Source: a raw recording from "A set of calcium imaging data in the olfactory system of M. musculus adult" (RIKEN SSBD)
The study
Two-photon GCaMP imaging in living adult mice of sensory neurons, their axon terminals in olfactory bulb glomeruli, and mitral/tufted cells, comparing activity during nasal airflow (natural breathing, artificial sniffing or continuous flow) and during odors at several dilutions.

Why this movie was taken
It is one trial of a series with acetophenone 1:100 or guaiacol 1:1000, under periodic or continuous airflow; another listed trial has the same caption. Here: acetophenone 1:100, continuous airflow (both inferred from file labels); the odor itself may be pulsed. Mitral/tufted cells of the olfactory bulb, probably dendrites in glomeruli (inferred); GCaMP variant not recorded. Both panels show the same 509 x 24 µm strip, 0.66 µm per pixel, enlarged 3x. Top, gray: fluorescence, fixed contrast, lightly smoothed. Bottom: dF/F against the mean of 47-52 s, 4 µm blur, detector offset not subtracted; black no change, red +30%, yellow +80%, white +150% or more, blue -25%, cyan -50%. 207 frames, 0.106 s apart, each the mean of 3 scans, cover 47.0 to 68.8 s of a 76 s recording. Stimulus times are not recorded; onset near 54 s is inferred from sampled trials of the series. No motion or bleaching correction.

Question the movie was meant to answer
Does fluorescence along the strip change around the odor period under continuous airflow, and if so where, when and in which direction?

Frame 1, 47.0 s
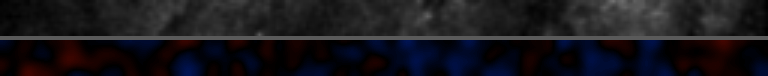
Mitral and tufted cells are the olfactory bulb's output neurons. Each sends an apical dendrite into a glomerulus, where axons of sensory neurons sharing one odorant receptor release glutamate onto its tuft. Periglomerular and granule cells inhibit these output cells, so an odor can raise activity in some glomeruli and suppress it in others. GCaMP brightens as calcium enters through voltage-gated channels and glutamate receptors, making it a slow, indirect report of firing and synaptic drive. Other work shows that many sensory neurons also respond to airflow pressure, so each sniff can impose a rhythm on the bulb. Continuous flow should remove most of that rhythm, letting this trial probe how the output cells respond to acetophenone, probably from about 54 s.

At 47.0 s the cells appear to be at rest. Resting GCaMP fills a hazy neuropil with brighter territories, probably tufts of separate glomeruli, divided by dimmer tissue; no individual cell can be securely outlined. The dF/F map shows only weak, small patches of increase and decrease intermingled along the strip, and the close-up finds both signs within one bright territory. Such a mosaic fits photon noise, perhaps with slight spontaneous activity, rather than coordinated excitation or inhibition of whole glomeruli. Because this moment belongs to the reference window, it cannot show whether airflow already drives tonic firing.

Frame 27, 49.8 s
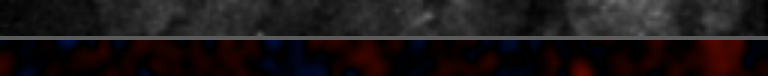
Before the expected odor, output-cell activity appears to fluctuate spontaneously, glomerulus by glomerulus. A territory about 45 µm wide, a quarter to a third of the way along the strip, sits 5-9% below its average from 47.4 to 48.0 s, then rises about 15% above it at 48.8 s and again by about 12% at 49.4 s, with a return to average between. The large bright territory farther along runs on its own course: it falls about 10% at 48.5-48.6 s and rises about 12% at 49.1-49.2 s. By 49.8 s both are near average, while the large territory's small neighbor is raised.

These changes fill whole territories and stop near their edges, so photon noise cannot be the whole explanation. Tufts sharing one glomerulus probably rise and fall together through common sensory input, dendritic glutamate and gap junctions. The two territories show no fixed relation in this interval, so independent fluctuations explain them better than mutual inhibition. The tissue does not slide sideways, although a slight change in depth cannot be excluded. No lasting change appears, and without a breathing record any link to airflow is untested.

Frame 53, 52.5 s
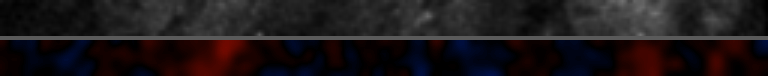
The output cells still seem to be in their pre-odor state, with glomerulus-sized calcium fluctuations but no sustained response. The territory a quarter to a third of the way along rises by about 6-8% at 50.3 and 50.7 s, falls by 51.0 s and is raised again at 52.0 and 52.5 s. Brief bursts of firing or shared synaptic input to its tufts could produce such transients.

The large bright territory dips twice, by about 11% at 50.8 s and 13% at 51.7 s, then rises to about 7% above average at 52.0 s, and the tissue on its near-side margin follows. In this interval the two territories tend to move in the same direction, which fits loosely shared input, perhaps residual breathing or centrifugal drive, although so few swings could agree by chance. Tissue movement in depth could lower both, but the tissue between them stays steady. By 52.5 s the large territory is back near average, so this swing is no sign of odor arrival.

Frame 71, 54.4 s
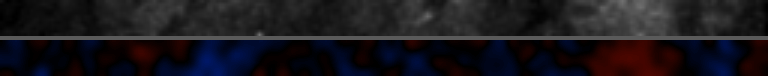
Mitral and tufted cell tufts are still fluctuating glomerulus by glomerulus, and no odor response can be recognized yet, although the inferred onset near 54 s has just passed. The territory a quarter to a third of the way along loses its rise by 52.8 s, rises again at 53.5 s and falls below average by 54.4 s. The large bright territory is raised by about 8-11% at 52.6 s and again at 53.0-53.2 s, lowered at 54.1 s and raised about 6% at 54.2-54.4 s. This last rise is no stronger than the earlier ones, so it cannot be assigned to acetophenone.

The two territories now tend to move oppositely, after moving together in the interval before, and across the whole pre-odor period their signals are uncorrelated. That favors independent spontaneous activity in each glomerulus over either shared input or mutual inhibition. Swings reversing within about 0.3 s are fast for many GCaMPs, but the two halves of the large territory rise and fall together, so photon noise is a minor part; slight tissue movement in depth remains possible. No steady airflow rhythm is apparent, as expected under continuous flow.

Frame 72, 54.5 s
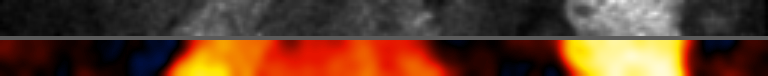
Several glomeruli's output cells have just been strongly excited, almost certainly by the odor reaching the nose. Within about 0.1 s the large bright territory, roughly 80 µm wide, climbs from slightly raised to more than double its reference signal. A stretch of about 175 µm, from just over a fifth to nearly three-fifths of the way along, rises about 30-65%; its stronger near-side part is the territory that fluctuated before the odor, which suggests at least two glomeruli. Sensory axons activated by acetophenone probably release glutamate together, making mitral and tufted tufts fire a synchronized burst that dendritic excitation amplifies.

The intervening tissue and the small far-side neighbor stay near baseline, and the edges are sharp, as receptor-specific input predicts and a focus shift would not. A pressure change at valve opening could contribute, but in a guaiacol trial of the same series the near-side part does not respond, so its burst here is odor-specific. No clear suppression appears. This jump shows that GCaMP rises can be rapid here; the 54.4 s rise might have been this response's first trace, but cannot be distinguished from fluctuation.

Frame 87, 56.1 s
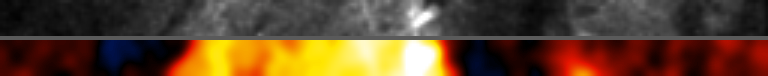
The odor-driven glomeruli now diverge in time. Output-cell tufts in the large bright territory stay near their peak, about +170%, at 54.6-54.8 s, remain strongly raised through 55.3 s, drop to roughly 40-55% above reference by 55.6-55.9 s and are nearly back by 56.1 s. The long stretch stays active, so odor removal alone cannot explain that decline. Receptor adaptation, periglomerular feedback or presynaptic inhibition of sensory axons could end it.

The long stretch instead pulses, with peaks at 54.7, 55.3 and 55.9 s, one every 0.6 s. Its near-side part is strongest at first, tripling its reference signal, and its peaks then shrink from about +200% to +190% and +160%. The far part strengthens over the same pulses, from about +100-130% to +150-190%. These opposite trends support separate glomeruli, one already adapting while the other builds up. The large territory adds only a small bump to its decline at 55.9 s. A compact bright element at the far end, perhaps a tufted-cell dendrite or soma, follows the far part. A second acetophenone trial pulses at the same times, so delivery of the stimulus, not free breathing or a network rhythm, probably sets the pace. Other work shows that mitral and tufted cells follow pulsed odor easily at this rate [PMC9145232].

Adjacent tissue dips slightly before each pulse, too weakly to establish lateral inhibition.

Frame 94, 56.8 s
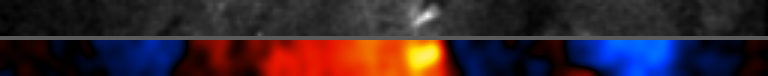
Output-cell tufts in the large bright territory now go from excitation to apparent suppression: their calcium signal falls below reference by 56.2-56.3 s, then to about 25% below by 56.8 s. Such a loss implies that some resting fluorescence reflected ongoing activity. Reduced glutamate release from sensory axons, periglomerular inhibition or a pause after the burst could silence these cells; when glutamate and calcium were imaged together, suppression of these tufts was nearly always matched by reduced glutamate [PMC8059884]. The dip stops at the territory's edges and spares a small element on its near-side margin, making a focus shift a weaker explanation.

The long stretch is still driven, so odor probably persists. It falls by 56.2-56.3 s, then pulses at 56.5 s, keeping the 0.6 s interval. The far part reaches about the same height as at 55.9 s and seems to have levelled off, but the near part peaks lower again, near +120%, and fades almost to baseline by 56.8 s while the far part and bright element remain raised. The near part is adapting or being shut down pulse by pulse. The large territory barely follows that pulse. Tissue just before the stretch is weakly lowered between pulses, too ambiguously to establish lateral inhibition.

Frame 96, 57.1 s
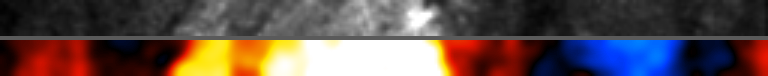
Output cells in the long stretch fire their next synchronized burst, about 0.6 s after the 56.5 s pulse. By 56.9 s the far part and its bright element are clearly rising, while the near part has barely begun. By 57.1 s most of the far part is near or beyond +150%, about as high as in its last two pulses, so its response has reached a plateau. The near part reaches only about +80%, less than half of its first burst, and a weaker band between them supports separate glomeruli. Both calcium levels drop between pulses, so each pulse is a fresh burst. The near part's decline under the same pulses fits adaptation of its sensory axons, depression of their transmitter release, or inhibition building within its glomerulus. The far part's plateau may be a steady drive or a flattening of GCaMP's response.

The large bright territory stays suppressed, about 25% below reference, and does not follow this pulse clearly. Its suppression does not deepen as its neighbors surge, so the frames offer no direct sign of pulse-by-pulse lateral inhibition; sustained inhibition or lost sensory drive fits better. Tissue just beyond the stretch rises by about 20%, perhaps from out-of-focus light or overlapping dendrites.

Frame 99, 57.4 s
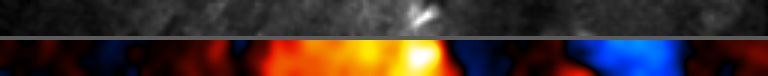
The output cells of the long stretch are coming off their burst, probably because excitatory drive pauses and pumps and exchangers clear calcium from the tufts. The near part falls from about +80% to almost baseline within 0.3 s, as the band beside it dips marginally below. The far part starts higher and falls to roughly +40-80%. So quick a fall suggests that firing largely stops between pulses and that the indicator is fairly fast.

The bright element at the far end stays near or above +150%, and as the surrounding neuropil dims it stands out as an oblique process, favoring a dendrite over a soma. Longer firing, slower calcium clearance or near-saturated GCaMP could keep it bright.

The large territory remains 25-30% suppressed while its neighbors quiet, again arguing against inhibition locked to each pulse. The small element on its near-side margin brightens at 57.2-57.3 s and then fades, perhaps belonging to a differently driven cell. Tissue between stretch and territory loses its weak rise along with the burst, consistent with out-of-focus light.

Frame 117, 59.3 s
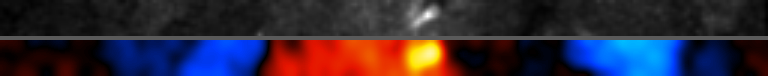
The glomeruli now split between sustained pulsing and suppression. Output cells in the long stretch's far part surge to about +150% or more at 57.7, 58.3 and 58.9 s, falling to roughly +25-50% between, and still keep the 0.6 s interval. The peaks stay level and so do the troughs, even in the bright dendrite-like element, so calcium is not building up: each surge must be a fresh burst, probably from pulsed sensory input that this glomerulus does not adapt to.

Tufts in the stretch's near part drop out. Their pulse reaches only about +20-25% at 57.7 s, shrinks to near baseline at 58.3 s, and by 59.3 s they sit about 25% below reference. They thus repeat, about two seconds later, the large territory's passage from excitation to suppression, perhaps through receptor adaptation or slowly building inhibition. They are not lowest during the far part's surges, which argues against instantaneous lateral inhibition but permits a delayed form.

The large territory sinks further, from about 30% to 35% below reference. Its far-side neighbor rises by 10-15% about 0.1-0.2 s after each far-part peak and then dips, so it follows the same pulses with a delay. Tissue near the strip's near end rises by 15-30% with each pulse, slightly ahead of the far part's peak, suggesting a mildly driven glomerulus.

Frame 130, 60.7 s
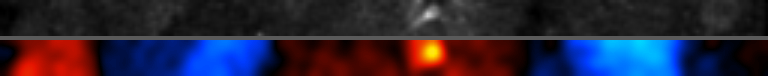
The far part's output cells fire two more synchronized bursts, then sink to their lowest calcium since the strong pulsing began. Their tufts reach about +150-190% at 59.5 s, fall to about +40% by 59.9 s and surge just as strongly at 60.1 s. The next burst was due to be climbing steeply by 60.6-60.7 s, but instead most of this tissue is only slightly above reference and the brightest point of the dendrite-like element has dimmed to about +85%. So the far part has missed its pulse. The full strength of the last burst makes gradual adaptation an unlikely cause; the pulsed sensory drive has more probably ended abruptly.

The suppressed tufts bordering the far part stay about 20-28% below reference, while their near-side neighbors briefly recover to or just above baseline at 59.7 and 60.2 s, suggesting separate inputs. The large territory remains lowered throughout, yet its small margin element and far-side neighbor rise weakly at those times, so the rhythm reaches cells around it.

The near-end glomerulus rises with every pulse, at 59.4, 60.0 and again at 60.7 s, when the far part fails to respond. Its tufts may react to each pulse with a long delay, making this the tail of the final one, or to a last cue, such as airflow, too weak for the far part.

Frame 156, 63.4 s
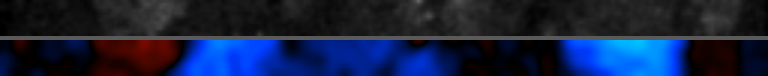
The odor-driven bursts have stopped, and several glomeruli settle into a lasting calcium low. The far part does not fire another pulse: its tufts fall below reference by 60.9 s and stay about 10-15% below through 63.4 s, far longer than the previous cycle, with its near-side border somewhat lower. The bursts ended at full strength, so acetophenone has probably stopped reaching the nose; gradual adaptation would not end them this way. The bright dendrite fades over about 1 s without rebounding, as expected if calcium is cleared after firing ends, and a point at its far end dims last.

The low stops at the dendrite's far side, where the pulsing stretch also ended. The tissue beyond it, which rose only weakly during the bursts, sits near or slightly above reference and probably belongs to a different glomerulus.

Tufts at the stretch's near side stay about 25-30% lowered and those in the large territory about 35-40%. Persistent inhibition, afterhyperpolarization or reduced tonic sensory release could hold them down; neighbors near baseline argue against general bleaching. The near-end glomerulus also quiets by 61.1 s, so its 60.7 s rise probably belonged to the final odor-driven activity.

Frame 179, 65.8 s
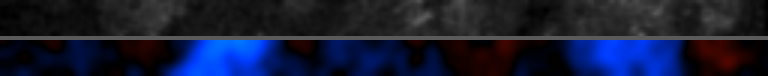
The output cells are beginning to recover from the calcium low that followed the odor, at different rates in different glomeruli. Tufts in the large territory stay about 35% below reference until 64.4 s, then climb gradually to about 20-25% below by 65.8 s, first at the near-side edge. The far part of the stretch drifts from about 10-15% below to nearly baseline. The stretch's near-side tufts barely recover, remaining about 25-30% lowered, although their suppression began later than the large territory's.

This uneven recovery argues further against bleaching and suggests that each glomerulus sets its own time course. Resuming tonic sensory release, as receptors or their terminals recover from adaptation, or waning inhibition could restore calcium. Fine bright detail returns in the large territory and the bright dendrite as their signal rises, while the detail of neighboring tissue keeps its pattern, so returning tuft activity explains this better than a shift in depth.

Tufts beyond the dendrite rise weakly at 64.2-65.0 s, then fade, without the former rhythm. No odor-like burst returns.

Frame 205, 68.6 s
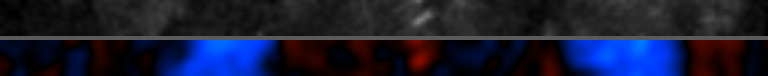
Fourteen seconds after the odor burst began, two glomeruli still hold their output cells in a calcium low while their neighbors have returned to near baseline. In the large territory, recovery continues to about 15-20% below reference at 66.0-67.3 s, then reverses within about 0.5 s to nearly 30% below by 67.7-68.0 s and stays near there. Renewed inhibition or a dip in tonic sensory drive could do this. The territory's fine detail fades as the low deepens, but neighboring tissue and the bright dendrite keep theirs, and a second acetophenone trial shows a similar recovery and relapse, so a depth change is an unlikely cause.

The stretch's near-side tufts stay about 25-28% lowered with little fluctuation, which fits sustained suppression or lost baseline drive. The far part finishes its drift to baseline, and its dendrite ends weakly raised, perhaps from modest spontaneous firing. The tufts beyond it rise weakly at 66.8 and 68.2 s and fade again, but no synchronized rhythm returns. Continuous flow alone, if still on, does not reproduce the odor-period bursts.

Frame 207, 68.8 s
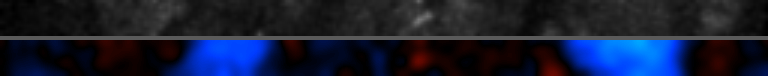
The output cells end the movie in much the same state: two glomeruli remain in a calcium low and the rest stay near baseline. The large territory's tufts sit about 30% below reference, perhaps slightly deeper than at 68.6 s, while its far-side neighbor loses most of its weak rise. Both changes are within earlier fluctuations, so they show no new inhibition. The stretch's near-side tufts hold at about 25% below, and the dendrite stays weakly raised.

Across this trial, then, calcium changes by glomerulus and in both directions: a brief burst in the large territory, ten bursts 0.6 s apart in the long stretch's far part until about 60 s, a fading series in its near part, and suppression outlasting the probable odor in two places. Odor-specific sensory drive, followed by adaptation or inhibition, would explain this pattern. A second acetophenone trial repeats the bursts at the same times, so stimulus delivery probably paced them; without a stimulus record, pulses of odor cannot be told from pulses of pressure that came with it. The low has not ended by 68.8 s, so its duration is unknown.

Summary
Mitral and tufted cells carry odor information out of the bulb. Sensory axons excite their tufts in glomeruli, local interneurons inhibit them, and GCaMP reports the resulting calcium. From 47.0 to 54.4 s the tufts showed only small, glomerulus-sized fluctuations. At 54.5 s the large territory and the long stretch were excited together, probably by acetophenone arriving. The large territory's burst was over by about 56.1 s, and its calcium then fell below reference. The stretch pulsed every 0.6 s. Its far part fired ten bursts, levelling off near or above +150% from 55.9 s until the last at 60.1 s. Its near part began strongest, near +200%, shrank with each pulse and sat about 25% below reference by 59.3 s. Pulsing stopped at full strength, and the far part dipped 10-15% before drifting back to baseline. At 68.8 s the large territory was still about 30% low and the near part about 25% low. Sensory adaptation, inhibition or lost tonic drive could produce these lows.

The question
Yes, fluorescence changes around the odor period, by glomerulus and in both directions. At 54.5 s the large territory and long stretch rise while the tissue between them stays near baseline. At 57.1 s the stretch is excited while the large territory is suppressed. At 63.4 s most of the stretch and the large territory are below reference, and at 68.8 s two lows persist. Sharp, stable borders and steady neighbors argue against movement or bleaching. A second acetophenone trial under continuous flow repeats the sequence, onset and pulse times. In a guaiacol trial the near part stays silent while the far part and large territory respond, so the pattern depends on the odor. Before the odor, continuous flow shows almost no rhythm, whereas in a periodic-airflow trial some glomeruli swing by 10-20% with each artificial sniff. Without a stimulus record or odor-free pulses, the movie cannot separate odor from any pressure change delivered with it. Unsubtracted detector offset means the percentages probably understate the true changes.

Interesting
1. Output cells pulsed every 0.6 s although airflow was labelled continuous. The rhythm is absent before and after the odor period and keeps the same times in a second trial, so stimulus delivery must pace it, not free breathing or a network rhythm. The odor was probably pulsed, and these cells can follow much faster odor pulses [PMC9145232]. Weaker ripples in neighbors that follow sniffs in the periodic-airflow trial leave room for small pressure pulses. Recording odor concentration and nasal pressure, with blank pulses, would separate these.

2. Two glomeruli passed from excitation to lasting suppression, about two seconds apart, and the large one partly recovered and relapsed. The replicate trial shows the same course, so it is not a chance depth shift. This suggests glomerulus-specific adaptation or inhibition, and a resting signal that includes tonic activity. Elsewhere, suppressed tufts nearly always had reduced glutamate input [PMC8059884], which favors lost sensory drive. Imaging glutamate or sensory terminals alongside tufts, and local GABA-receptor block, would test it.

3. Neighboring tufts answered the same pulses in opposite ways. The near part's peaks fell from about +200% to almost nothing in seven pulses, while the far part's grew over three and then held. The most sensitive receptors may adapt fastest, though inhibition within the glomerulus is possible. I am confident in the divergence, less so in the cause. In the periodic-airflow trial the near part failed even sooner. Lower concentrations, with terminals imaged too, should slow the decline if adaptation causes it.

